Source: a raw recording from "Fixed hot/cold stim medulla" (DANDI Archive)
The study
The authors image neurons in live larval zebrafish by two-photon microscopy while the water flowing past is warmed and cooled, to ask how the medulla represents hot and cold.

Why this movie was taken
It is one of many planes recorded one after another, each during its own run of the same roughly 18 min temperature sequence; it was not chosen for what it shows. Fish 89, 7 days old, nac -/-, Elavl3-H2B:GCaMP6s; plane index 15, aimed at the medulla, possibly including neighbouring regions. The single grey panel shows nuclear GCaMP6s: each small spot is a nucleus, brighter when its neuron is active. Approximate temperatures: 24.6 °C at start; 18.0 by 75 s; 25.6 by 102 s; 23.7 by 133 s; 31.0 by 156 s; 28.4 by 193 s; 34.5 by 220 s; about 32.4 from 248 to 316 s; 17.5 by 411 s, held to 497 s; about 25.2 from 538 to 624 s; 33.2 by 662 s; 32.0 by 740 s; about 25 from 806 to 864 s; about 17.7 from 921 to 969 s; 30 by 1003 s; 24.9 by 1049 s; 31.4 at 1068 s. Each of 171 frames averages 6.3 s, hiding faster changes; pixels 0.893 µm; smoothed, fixed contrast. Motion and bleaching are uncorrected; focus may drift; orientation may be rotated or mirrored.

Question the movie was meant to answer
Does nuclear calcium signal in this plane change with water temperature and, if so, where and when?

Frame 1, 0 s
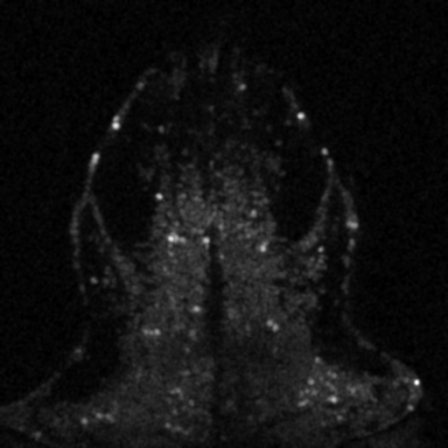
The medulla, the caudal hindbrain, receives temperature information from trigeminal and other somatosensory afferents and drives swimming through reticulospinal neurons. In other work on larval zebrafish, hindbrain neurons include cells tuned to heating or cooling, to absolute temperature or its rate of change, and cells that follow swimming instead. Here elavl3 drives GCaMP6s into neuronal nuclei. Nuclear calcium lags spiking by seconds, so each 6.3 s average reports sustained activity rather than single spikes. The experiment will warm and cool the water repeatedly to ask which neurons follow it.

At about 24.6 °C, before any large temperature change, most neurons are dim. Densely packed nuclei form two halves along a dark midline, probably a ventricle or a nucleus-poor seam. Brighter nuclei are scattered singly or in small groups beside the midline, and a larger cluster occupies one side of the broad end, probably toward the cerebellum or midbrain, with fewer bright nuclei opposite. Brain tilt could create that imbalance. The dark lateral spaces are probably the ear regions, and the surrounding outline is skin, whose bright spots need not be neurons.

One frame cannot separate activity from strong expression or high resting calcium, so this is only the baseline for comparison.

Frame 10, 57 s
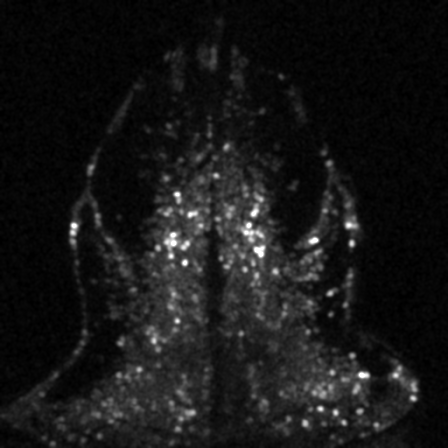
Many medullary neurons on both sides of the midline are raising their nuclear calcium, probably because the water is cooling toward 18 °C. Only a few neurons are bright until 25 s, including a small group beside the midline. By 38 s, near 23 °C, more have joined at the level of the presumed ear, and by 57 s they form roughly matching bilateral clusters about 70% brighter than at 13–25 s, with scattered cells also brightening toward the broad end. This spread suggests growing recruitment or calcium accumulating in the nuclei. Small cells lateral to the brain on one side also brighten and could be sensory ganglion neurons.

The nuclei keep their places from 13 s, which favours a real rise, but cells along the body outline brighten by nearly as much, so surface cells may respond too, or focus or a brighter indicator in the cold may add to it. Swimming or arousal could also recruit these cells; rewarming will help test this.

Nuclei and skin change abruptly between 0 and 13 s. At 6 s paired cells beside the midline and at ear level brighten for one average at steady temperature as the tissue shifts, which fits a spontaneous movement. This makes 13–25 s a better baseline than the first frame.

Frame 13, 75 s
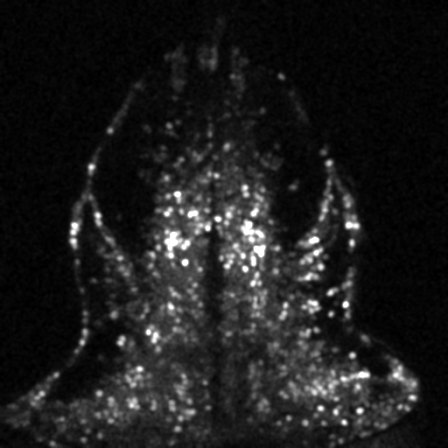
Medullary neurons keep gaining nuclear calcium as the water approaches its cold low of about 18 °C. The same bilateral clusters at the level of the presumed ear brighten steadily to a little over twice their 13–25 s level, and neighbouring cells join them, especially beside the midline. This is what sustained or growing cold drive would produce, although slow calcium build-up in nuclei could prolong the rise after firing has levelled off.

On one side, the oblique rows of cells lateral to the brain keep rising through 75 s and reach half of their gain about 5 s after the central clusters. If they are sensory ganglion neurons, this order does not suggest that they started the central response. Neurons toward the broad end also brighten, more on that same side.

Part of the wider change need not be neuronal. Cells along the body outline brighten in the same proportion as the clusters, so surface cells may respond to cold as well, or the indicator or focus may change, while a few isolated medullary nuclei fade. The persistent central clusters are therefore the safer evidence, and cold still cannot be separated from swimming or arousal.

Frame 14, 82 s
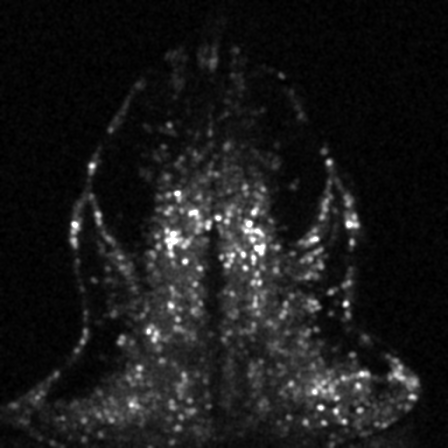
The central medullary clusters keep high nuclear calcium on both sides of the midline as rewarming begins. The water has probably warmed only a degree or two from its low, so cold-driven neurons may still be receiving input, and nuclear GCaMP6s also clears slowly. Their persistence therefore does not yet separate a response to absolute cold from one to cooling, or from swimming or arousal.

Elsewhere the signal falls unevenly. The oblique rows and small groups lateral to the brain on one side dim clearly, as do some neurons toward the broad end, while the nearby bright skin spots change less. These cells may be losing drive sooner as cooling stops. However, the rows also change shape and a few separate medullary nuclei beside the midline become clearer, so a slight shift or tilt of the imaging plane probably contributes. This weakens the lateral rows' earlier rise as evidence of sensory activity; the central clusters remain the better test as the water warms.

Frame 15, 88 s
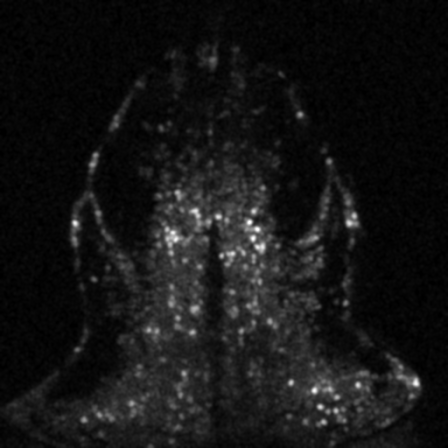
The central medullary clusters are probably beginning to lose calcium as the water rewarms through roughly 21–22 °C, as expected if cold or cooling had been driving them. Neurons at the presumed ear level dim on both sides of the midline but remain among the brightest in the medulla, which fits slow nuclear calcium clearance or some remaining drive.

The size of the fall cannot be trusted, because the tissue has also moved. Many skin spots fade too, the lateral rows blur into streaks, and several isolated medullary nuclei disappear while others appear nearer the broad end, along both sides of the midline. These swaps more likely reflect a shifted plane, or movement during the average, than neurons switching on and off together. A swim or struggle could have caused the movement, but the tail is not visible. The test is whether the clusters keep falling once the tissue is steady and warm.

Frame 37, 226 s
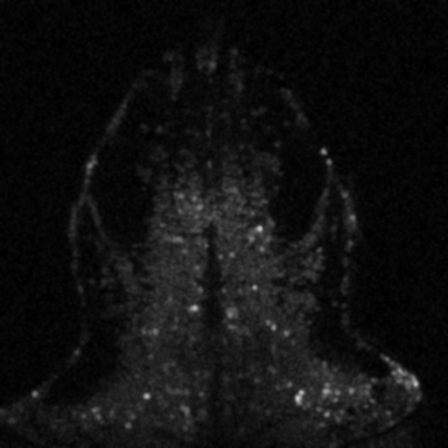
The central medullary clusters return to their pre-cooling nuclear calcium by 94–101 s, with the water at only about 23–25 °C, as expected if cold or cooling drove them. Both sides partly brighten again from about 107 s, by a fifth to a third, as the water slips toward 23.7 °C. That rise lasts to 144 s, when rapid warming has already reached about 27 °C, and then drops by 151 s. The small cooling may have started it but cannot explain all of it. At 144 s paired cells beside the midline, nearer the broad end, also brighten weakly where cells lit at 6 s, so swimming or a struggle may contribute. Only weak, scattered signal returns at 182–201 s, so the small later cooling has no clear effect.

The plane shifts with the temperature swings: the midline seam reaches farther toward the narrow end through much of 113–201 s and is shorter again by 214 s. At 226 s the plane matches 88 s only roughly, so the fall by 94 s, which came before most of this shift, is the better sign of a real calcium loss. Near 34 °C, no comparably broad population has switched on; a few neurons at one side of the broad end stay bright.

A few cells at the seam's tip are intense at 113–132 s, dim by 157 s and partly return at 182–195 s. They follow the shift of the plane, so their fading need not reflect warming.

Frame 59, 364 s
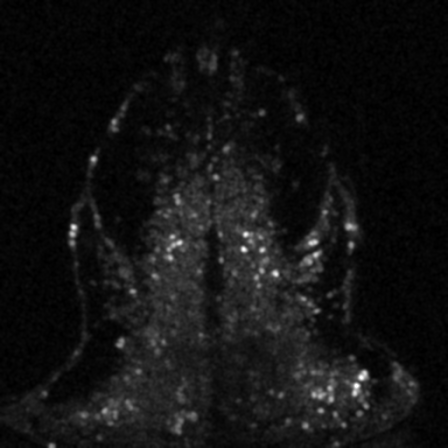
Medullary neurons begin to be recruited again as the water cools from its warm hold, supporting a link between the first bilateral response and cooling. During the hold near 32.4 °C, they show only modest, steady signal, including a string of cells on one side of the midline. A few ear-level neurons strengthen by 320–339 s, and by 364 s about ten distinct bright cells stand out across both clusters, although each cluster as a whole has gained only about 15%.

The oblique lateral rows gain more: roughly a fifth by 339 s and half by 364 s, and cells along the body outline and at one side of the broad end rise from about 352 s. In this cooling the peripheral cells therefore lead the central clusters by 10–25 s, unlike the first time. Sensory neurons feeding the medulla would produce that order, but the rows' identity is unknown and a slow drift of the plane could add to it.

At 364 s the water is probably near 25 °C, and the clusters are about as bright as at the start, at a similar temperature, and only slightly brighter than during rewarming. The response so far cannot separate falling temperature from a cold threshold, and swimming or arousal could contribute.

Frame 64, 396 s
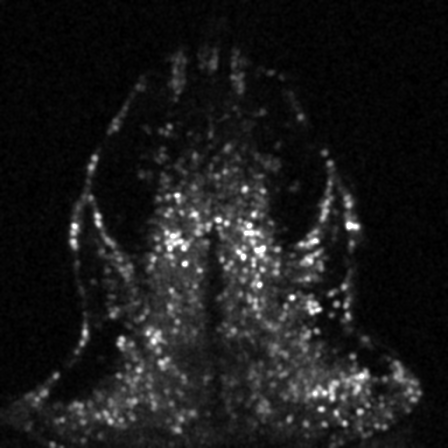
Medullary neurons are being recruited step by step as cooling continues, with water probably nearing 20 °C by 396 s. Clearly bright nuclei in the field rise from roughly 50 at 364 s to nearly 200. The ear-level clusters strengthen on both sides while the lateral rows and groups and a compact patch toward the broad end, which began earlier, keep gaining. By 383 s cells around the tip of the midline seam have joined, and by 396 s the central clusters have caught up and many more neurons are active. Peripheral cells starting first and central cells growing later would fit sensory input spreading through the circuit, although different cold thresholds or slow nuclear calcium accumulation could also produce it.

Many landmarks hold position and many neighbouring nuclei stay dim, so recruitment is selective. At 396 s the two outer columns of nuclei at the narrow end roughly double together while the column between them does not. They look like the same nuclei in place, so this is probably the start of a separate bilateral recruitment toward the cord.

Cells along the body outline also brighten steadily, so surface cells or a brighter indicator in the cold probably share in the rise. The coming cold hold should help distinguish sensitivity to cooling from sensitivity to sustained cold.

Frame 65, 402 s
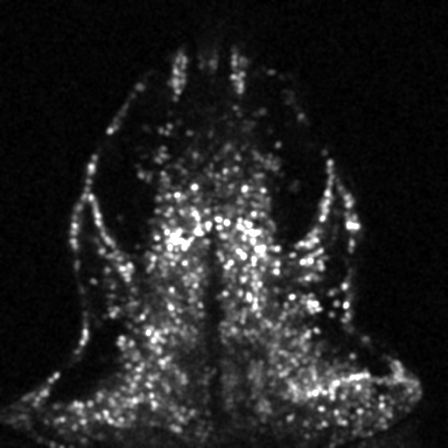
Medullary neurons make an abrupt jump in nuclear calcium as the water nears its cold low, probably around 19 °C. The ear-level clusters gain about half again on both sides within one average, bright cells nearly bridge the tip of the midline seam, and more neurons join along both sides of the seam toward the broad end. Cold drive may be reaching less sensitive neurons.

The strongest step is in the two outer columns of nuclei at the narrow end, which more than double on both sides together and stand about fivefold or more above their level at 390 s, while the middle column barely changes. The same nuclei stay in place as they brighten, so this is probably real activity. Caudal motor or premotor neurons are a plausible guess, in which case the jump may include a swim or struggle. The first cooling reached about 18 °C without this response, so a fixed temperature threshold alone is not enough.

At one side of the broad end a chain of nuclei, partly lit at 396 s, becomes continuous. Cells along the body outline rise by only about a quarter to a third, so a general brightening cannot account for the jump. Activity that persists would favour sustained cold drive.

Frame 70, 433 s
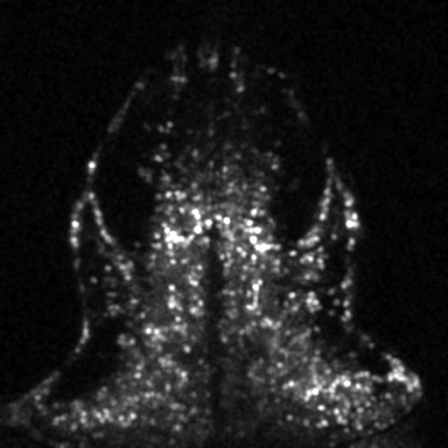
Many medullary neurons lose nuclear calcium during the cold hold, while the ear-level clusters and cells at the tip of the midline seam remain the brightest. The population keeps climbing after 402 s and peaks at 415 s, just after the water reaches about 17.5 °C, with the clusters about fourfold above their warm level, so the jump at 402 s was not movement during one average. From 421 s the signal falls on both sides of the midline; by 433 s the ear-level clusters have lost about a quarter to a third and the lateral rows more. Loss of a cooling signal or adaptation to steady cold would explain this, while the persistent clusters could still be receiving cold drive or clearing calcium slowly.

The outer columns at the narrow end fall fastest, from their high at 402–415 s to less than half by 427 s, with the same nuclei still visible and the middle column steady. This transient fits a brief motor episode or cells that follow cooling rather than cold.

The chain of nuclei at the broad end persists and dims gradually with its neighbours, and a similar chain was bright at 75 s, so it is probably a real group of cold-responsive cells. Some cells beside the seam change as the plane drifts, so the exact size of the fall is uncertain.

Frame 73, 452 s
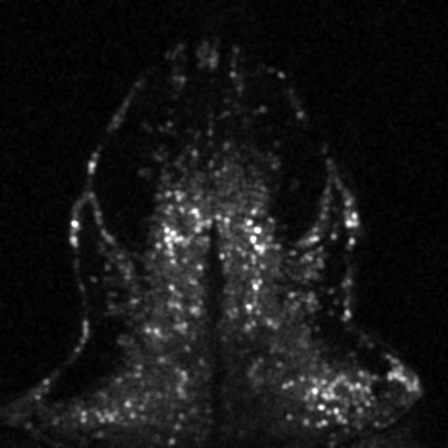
Medullary neurons keep losing nuclear calcium although the water stays near 17.5 °C, so much of the population does not hold its peak response to steady cold. The decline is gradual across successive averages and includes both ear-level clusters, cells at the tip of the midline seam, the lateral rows and neurons toward the broad end. Loss of the cooling signal or adaptation could explain this; waning swimming or arousal could too.

The fall is uneven. The ear-level clusters shrink to a core of bright cells on each side, and a few isolated cells beside the midline barely change. About 40 s into the cold hold, slow calcium clearance alone is a weaker explanation for this core, which may still receive cold drive. The isolated cells may simply have high resting signal or expression, since similar ones stayed bright in warm water. The outer narrow-end columns are nearly back to their level before the jump.

Most nuclei hold position, but cells along the body outline fade by about a quarter, almost as much as the ear-level clusters. Surface cells may therefore be adapting too, or focus and indicator brightness may contribute. Rewarming will test the persistent core.

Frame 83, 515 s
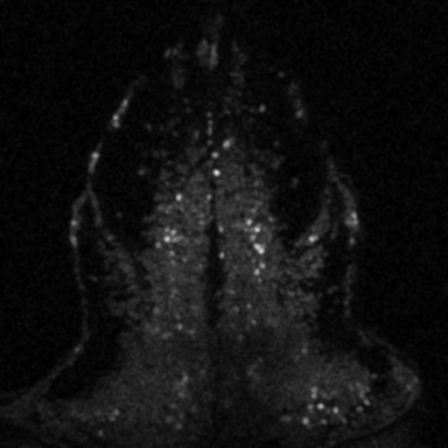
A core of ear-level medullary neurons keeps raised nuclear calcium on both sides through the end of the cold hold, then loses much of it as the water rewarms. After more fading by 471 s, this core stays about 1.6 times its warm-hold level through 496 s, over 80 s after the water reached about 17.5 °C, and is only slightly lower at 503 s as warming begins. Slow indicator clearance is therefore unlikely to explain it, and these cells probably receive sustained cold drive alongside others that adapt or follow cooling.

By 515 s, probably near 21 °C, the core dims quickly, and many scattered cells along the midline and at the broad end nearly vanish. Cells along the body outline behave in the same way: they hold about twice their warm level through the plateau and fall with the core. Typical medullary tissue is only about a sixth brighter in the cold than afterward, so uniform indicator brightening is too small an explanation, but the sustained cold signal is not confined to the medulla. Loss of swimming or arousal remains possible.

The seam gradually extends toward the narrow end from 465 s, and bright cells appear at its tip. As at 113–132 s, plane drift probably exposed them; their persistence at 515 s gives no sign of the cold-linked fall.

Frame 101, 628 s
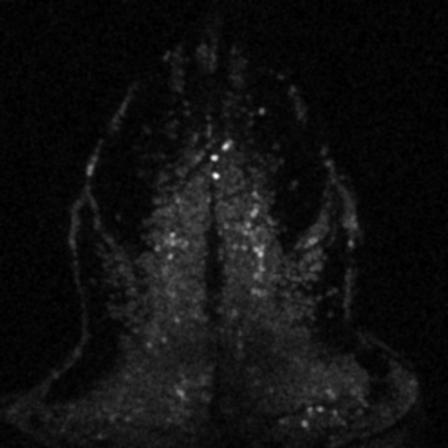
The ear-level medullary clusters settle to a much weaker nuclear calcium signal as the water rewarms and stays near 25 °C. Both dim further by 534 s and remain modest at 553–572 s. They are then only slightly weaker than at 364 s, when the water was cooling through a similar temperature, so any effect of thermal history is small here.

At 528 s, during warming through about 23 °C, paired groups flanking the midline nearer the broad end brighten for a single average, with a column of cells along one side of the medulla. Their nuclei are sharp and both sides light together, so this is probably real, brief activity, perhaps a swim or struggle. Warming may have provoked it, though the tail is not visible.

From 591 s, a few cells in both clusters become clearer, including the string on one side seen during the warm hold, and by 622 s the clusters are about as bright as at 364 s. Because temperature is steady, this may reflect tonic activity, recovery after warming or a returning focal plane. Bright cells at the broad end swap sides and partly return, which favours plane drift.

Paired cells at the seam's tip peak around 553 s. One side then fades, but two midline cells stay intense. They were bright near 25 °C before too, so the coming warming can test whether heat suppresses them.

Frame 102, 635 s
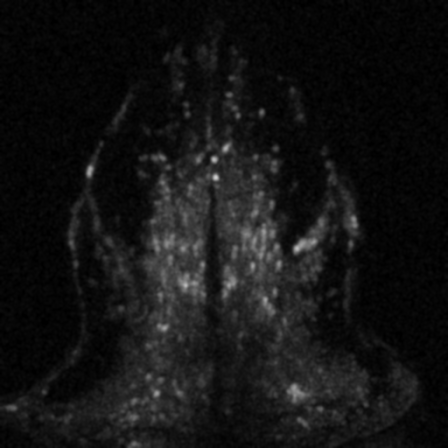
Many medullary neurons gain nuclear calcium as rapid warming starts, with water probably near 27–28 °C, while the tissue moves. Paired groups flank the midline, nearer the broad end than the cold-responsive cores, and roughly double in signal; cells also appear on both sides near the seam's tip. They lie where paired groups brightened briefly at 528 s during the previous warming, when the nuclei were sharp, so this is probably a real bilateral population rather than only displaced tissue. Warming-driven input or recruitment during a swim or struggle could drive it.

Ear-level nuclei stretch into streaks along the body axis, and the one-sided string loses its form. Nuclei at the broad end also swap, while the skin outline barely shifts. Movement within the average probably inflates the spread. Warming and movement coincide, so a heat-evoked struggle is plausible, but unproven without the tail.

The two midline cells stay in place and are about as bright as before, showing no clear heat suppression yet. Paired groups that persist once the nuclei sharpen would strengthen the case for recruitment.

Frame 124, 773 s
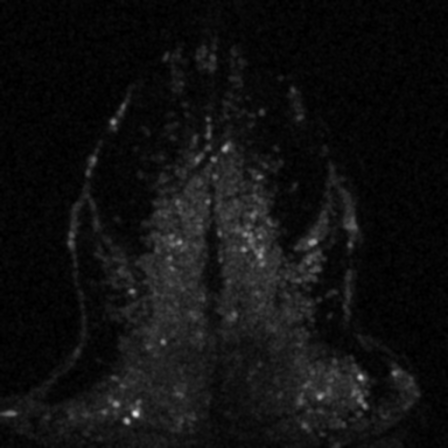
Most medullary neurons fall to low nuclear calcium during the warm period, then a few ear-level cells begin to regain it as the water cools. The paired midline groups seen at 635 s are still bright at 641 s, near 30 °C, with the nuclei now sharp, and are gone by 647 s. That makes them a real, brief recruitment, as in a swim- or struggle-related response, and not sustained heat drive. The weaker pair visible from 678 s lies nearer the broad end and changes little.

From 704 to 748 s, small ear-level groups remain modestly active on both sides, much as in the earlier warm hold. By 773 s, probably near 28–29 °C, the one-sided string gains brighter cells and the lateral rows on that side strengthen slightly. With outlines fairly steady, this fits early recruitment by cooling from recent warmth, though the opposite cluster barely joins.

The two midline cells dim within one average at 641 s, as the tissue shifts, and stay weak after the seam shortens. A changed plane therefore explains them at least as well as heat suppression. Scattered broad-end neurons brighten in both warm and cooling water, so they show no clear temperature preference.

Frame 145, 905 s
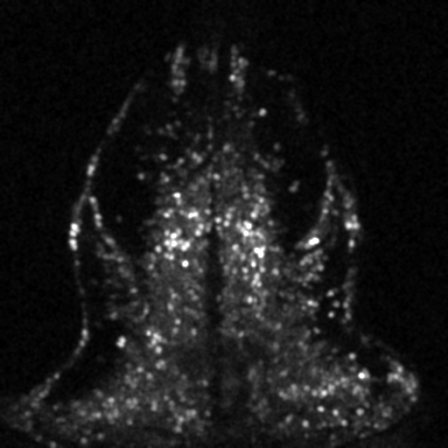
Medullary neurons respond strongly to cooling for a third time, mostly once the water drops below about 23 °C. As it cools to about 25 °C by 804–817 s, a few ear-level cells on both sides strengthen, by about as much as at 364 s in a closely matching plane. The lateral rows and scattered outlying cells gain less than they did then, perhaps because this step was slower. During the steady hold a few core cells stay active, and one side strengthens by 861 s, so they may be tonically active. When cooling resumes, the string extends slightly by 880 s, probably near 23 °C. By 905 s, probably near 20 °C, both clusters are intense, and cells along the midline, lateral to the brain and across the broad end have joined.

The matching response near 25 °C in both coolings supports a core that starts responding at mild cooling and a larger population that needs deeper or faster cooling.

The lateral rows rise with or after the core this time, so their earlier lead does not repeat. At 905 s, the outer narrow-end columns again brighten severalfold on both sides while the middle one does not, as at 396–402 s, which suggests a second bilateral recruitment near 20 °C.

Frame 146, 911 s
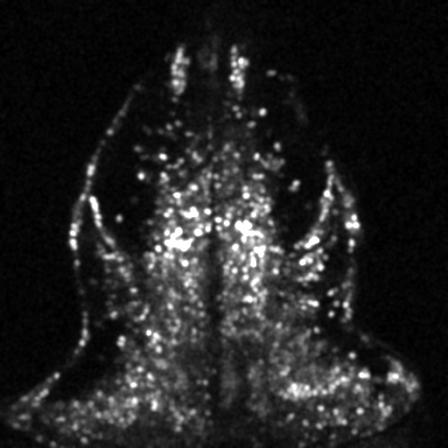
Medullary neurons make another abrupt jump in nuclear calcium as the water nears its cold low, probably around 19 °C, close to where they jumped at 402 s. Both ear-level clusters gain more than half again in one average and neighbouring nuclei merge into solid patches, and dimmer cells along both sides of the midline join. The core nuclei and isolated cells toward the narrow end hold position, so this is largely a real rise. Its recurrence makes the 402 s jump more credible as cold-linked recruitment, perhaps of neurons with colder thresholds.

The two outer narrow-end columns make the largest step, more than doubling on both sides together to several times their level before this cooling, while the middle column changes little. If they are caudal motor or premotor neurons, as I suspect, a cold-evoked swim or struggle accompanies both jumps.

The lateral rows on one side now nearly double, after the core was already intense, so they show no lead here.

The ear linings and outline cells brighten too, and the chain of nuclei at the broad end lights again where it did at 402 s, with some rearrangement around it. Persistence through the coming cold hold would favour sustained cold drive.

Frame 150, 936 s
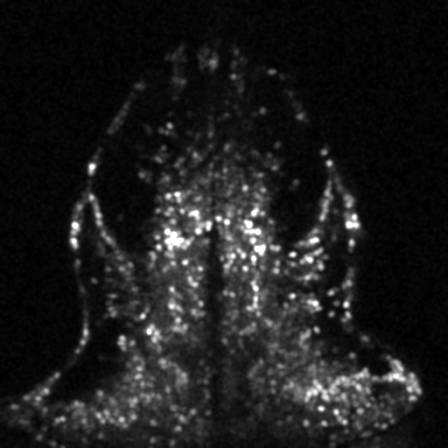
Many medullary neurons start losing nuclear calcium almost as soon as cooling stops, while the ear-level core stays bright on both sides. The population peaks at 917 s, with cells on both sides of the midline and the lateral rows stronger than at 911 s. Signal then falls steadily from 924 s, just after the water settles near 17.7 °C. The earlier cold hold showed the same sequence, so loss of the cooling signal or fast adaptation probably drives the decline, although swimming or arousal could wane on the same schedule.

The loss is uneven: diffuse neighbours dim most, leaving bright core nuclei and the one-sided string standing out. About 15 s into the hold, slow calcium clearance could still sustain that core.

The outer narrow-end columns peak at 911 s, one average before the rest, and are nearly back to baseline by 936 s while the middle column holds steady. They behaved the same way in the previous hold, so they probably carry a brief cooling-linked or motor signal. The chain of nuclei and skin at one side of the broad end stay fairly bright, which argues against uniform dimming.

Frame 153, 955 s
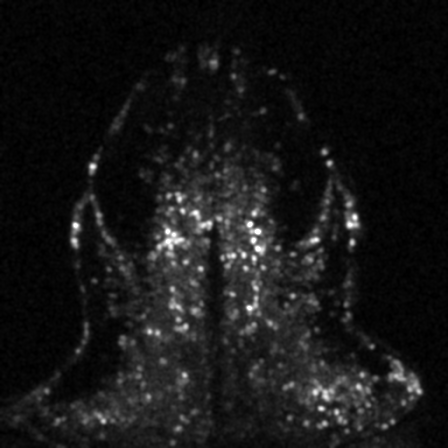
Many medullary neurons keep losing nuclear calcium in steady cold near 17.7 °C, repeating the decline of the previous cold hold. The fall is gradual over successive averages and strongest lateral to the brain, where the oblique rows and small groups on one side dim sharply and the weaker cells opposite also fade. Having brightened late and dimmed early, these lateral cells look transient, as expected from adaptation, lost cooling drive or waning arousal.

The ear-level core shrinks but persists about 35 s into the hold: several nuclei on one side stay intense, while the opposite patch thins into separate cells. The string also remains, and one cell at its broad-end tip brightens slightly as its neighbours dim. Continuing cold drive to a subset therefore explains the core better than slow clearance alone.

Core nuclei and the seam tip hold position. The chain of nuclei at the broad end thins into separate cells as it did in the previous hold, losing about two fifths of its signal since 936 s. It therefore probably belongs to the transient cold-responsive population.

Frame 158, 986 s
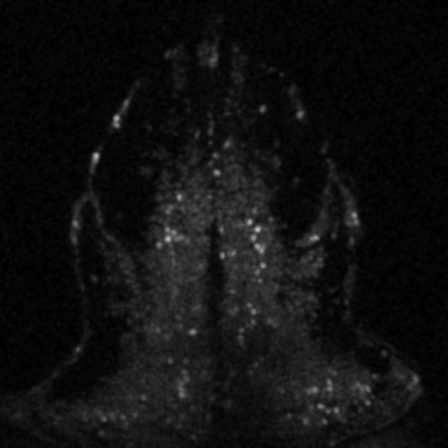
The ear-level medullary core keeps raised nuclear calcium on both sides through the end of the cold hold, then loses it quickly as the water rewarms, as it did at 515 s. Surrounding neurons keep fading through 967 s, but core nuclei are still bright at 974 s, over 50 s after the water reached about 17.7 °C. They weaken by 980 s and drop most by 986 s, probably near 24 °C. This repeat strengthens the case for a subset receiving sustained cold drive that rewarming removes, though arousal or swimming could end on the same schedule.

The core nuclei dim in place while the dim tissue around them stays visible. However, the ear linings and skin also fade, so focus or warmer, dimmer indicator probably exaggerates the fall. From 967 s the plane also drifts: nuclei at the broad end rearrange, a short chain below the string sharpens, and an isolated cell toward the narrow end appears. The string's loss is therefore less certain than the core's.

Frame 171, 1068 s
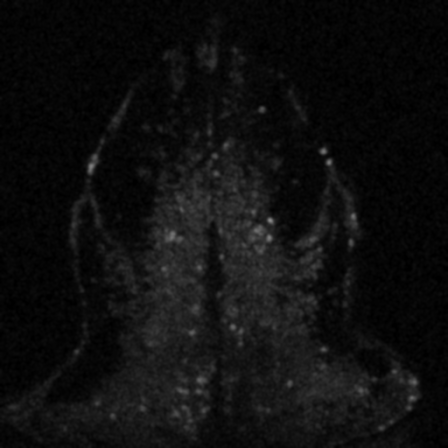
The ear-level medullary core keeps losing nuclear calcium as the water warms to about 30 °C, then partly regains it as the water cools again. During the fast warming, at 993 s and probably near 25 °C, the paired groups beside the midline light up on both sides for one average and vanish by 999 s, with the same layout as at 528 s and a similar one to 635–641 s. This third sharp bout during warming fits a swim- or struggle-related population, perhaps provoked by heating, but cannot show that heat itself drives it.

Both core sides are weak by 1011 s, gain a little by 1030 s, and by 1043 s, near 25–26 °C, are modestly brighter, with neighbours along the body axis. They fade from 1055 s as warming resumes. This fits a mild cooling drive, well short of the response to deep cold, though arousal could contribute.

Paired seam-tip cells are already bright at 1011 s in warm water, which weakens my earlier suggestion that heat suppresses them. They peak at 1043–1049 s and fade by 1068 s, but the seam lengthens and shortens with them, so plane drift probably explains much of this. Broad-end nuclei also swap repeatedly.

Near 31 °C, no broad population stays on. The best-supported sustained temperature signal in this plane is therefore the bilateral cold response.

